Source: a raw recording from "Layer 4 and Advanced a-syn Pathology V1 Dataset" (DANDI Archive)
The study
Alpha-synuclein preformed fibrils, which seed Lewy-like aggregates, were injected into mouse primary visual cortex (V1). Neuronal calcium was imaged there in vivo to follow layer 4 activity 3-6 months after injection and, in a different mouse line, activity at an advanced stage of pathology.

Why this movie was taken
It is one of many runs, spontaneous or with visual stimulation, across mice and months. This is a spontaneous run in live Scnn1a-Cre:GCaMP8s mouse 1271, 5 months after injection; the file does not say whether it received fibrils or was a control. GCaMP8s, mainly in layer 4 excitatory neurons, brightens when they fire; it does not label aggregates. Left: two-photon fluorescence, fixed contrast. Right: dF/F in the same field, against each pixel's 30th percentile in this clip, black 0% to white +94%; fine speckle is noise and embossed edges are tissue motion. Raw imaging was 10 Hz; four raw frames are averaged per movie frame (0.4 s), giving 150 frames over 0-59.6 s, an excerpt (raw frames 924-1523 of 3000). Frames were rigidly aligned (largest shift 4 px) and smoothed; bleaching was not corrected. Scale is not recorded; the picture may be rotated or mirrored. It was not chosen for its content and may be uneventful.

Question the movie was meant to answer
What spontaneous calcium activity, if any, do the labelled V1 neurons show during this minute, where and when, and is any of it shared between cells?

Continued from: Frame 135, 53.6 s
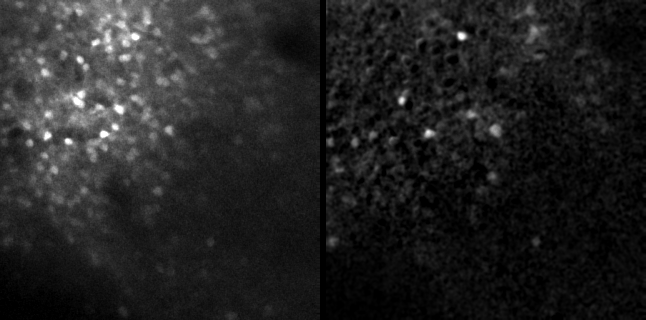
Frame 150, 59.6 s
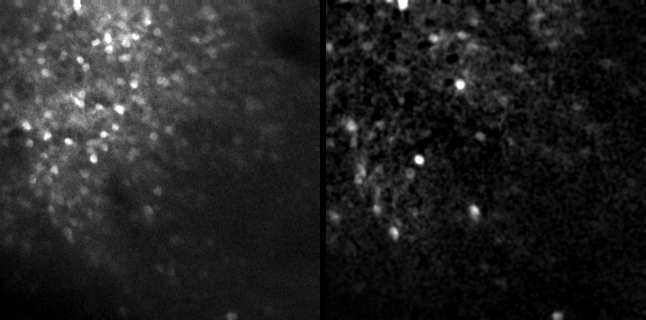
Firing passes through several neurons beneath a weak, fluctuating shared signal, and the excerpt then ends with another lift and tissue movement. The upper-patch neuron that flared at 53.6 s fades by 57.6 s, and a compact spot in the far upper sparse tissue stays bright over the same seconds. A row across the patch is jointly active at 55.6 s as neuropil climbs to a modest peak at 56.0 s. By 56.8 s a cell at the row's far end and one in the sparse region become bright, and both then dim, as expected after brief bursts.

The very bright interior neuron sinks close to its surroundings by 54.4 s, then jumps at 56.0 s and stays strong through 57.6 s, so it has another separate episode of firing.

As neuropil returns to near baseline at 57.6 s, a lower-patch neuron is quiet; it is bright by 58.4 s and still is at 59.6 s, which suggests sustained spiking. The upper neuron that fired from about 31 to 49 s also brightens again. Neuropil lifts at 59.2-59.6 s, but holes and smeared somata then show a tissue shift, so other newly bright cells, including one at the field's margin, may be firing or merely displaced. Over the minute, brief shared rises overlie largely cell-specific firing.

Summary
These V1 neurons, mainly layer 4 excitatory cells, integrate thalamic and recurrent input; GCaMP8s reports their spiking through calcium entry. Over the minute, small, changing sets of somata fired beneath repeated rises in neuropil, the pooled signal of many processes. Those rises spanned the field, sparse side included, and reached roughly 10-20%. The clearest came at 0.4-1.2, 10.4-12.0, 18.0-18.4, 19.6-20.4, 22.4-23.2, 40.8-45.2 (the longest), 47.2-47.6, 48.8 and 50.8-51.6 s, with weaker or single-frame ones between. The brightest somata changed only about half as much as the tissue around them, so uniform brightness changes are unlikely to be the main cause. Somatic events lasted a median of 2.4 s, but a few cells stayed raised far longer, including an edge neuron from 10.4 to about 25 s and an upper neuron from about 31 to 49 s. These probably kept spiking, often while neuropil was quiet. Lateral tissue shifts after alignment were under one pixel; slight blur at 6.8-10.4, 30, 53.2 and 58.4-59.6 s makes the faintest changes there uncertain.

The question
The movie answers this largely. Spontaneous activity is clear: isolated somata rise far above baseline while neighbours do not, as at 0.0, 12.4 and 31.2 s, mostly in and beside the dense patch but also in the sparse region. Some is shared. Among about 100 somata, onsets clustered in time about twice as strongly as in time-shuffled traces, and they tended to fall in the same 0.4 s frame as a step up in neuropil (r about 0.5). Sharing was partial: it never recruited all cells, and two lower-patch neighbours that fired in step at 10.4-12.0 s fired apart after 14 s. Residual neuropil bleeding into somata may inflate the match. Similar neuropil fluctuation appears in runs from two other mice, and other V1 work found neuropil coherent over at least 200 µm (PMC5519560). In other work, fibril-seeded mice showed raised spontaneous activity and synchrony in layer 2/3 (PMC8643497), but this animal's treatment is unknown and nothing here shows an effect of alpha-synuclein.

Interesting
1. A few neurons stayed active for many seconds, including while neuropil was quiet (14.8-17.2 and 33.2-36.8 s). This could mean tonic input or raised intrinsic excitability; slow clearance in unhealthy cells is an alternative, though the repeated dips and rises within these epochs favour spiking. Confidence in the prolonged signal is high, in its cause low. Targeted recordings with simultaneous imaging, compared between fibril and control mice, would separate these.

2. Somata and neuropil mostly rose in the same frame, with no general lead by either; early cells at 21.2 and 50.4 s are exceptions at most. Common input and recurrent recruitment both remain possible. Confidence is moderate that neither leads by 0.4 s or more. Faster imaging with neuropil subtraction, then single-cell optogenetic stimulation, would test it.

3. Some neurons re-enter activity: the same edge cell is bright at 0.0 and 12.4 s, the same upper-patch cell at 12.4 and 31.2 s, and one interior cell near 20, 45, 50 and 57 s. A small, highly active subset may carry much of the spontaneous firing. Confidence is moderate to high, since residual shifts are smaller than a cell. Registered traces across the full run and across months, alongside running and pupil recordings, would show whether the subset is stable or depends on arousal.

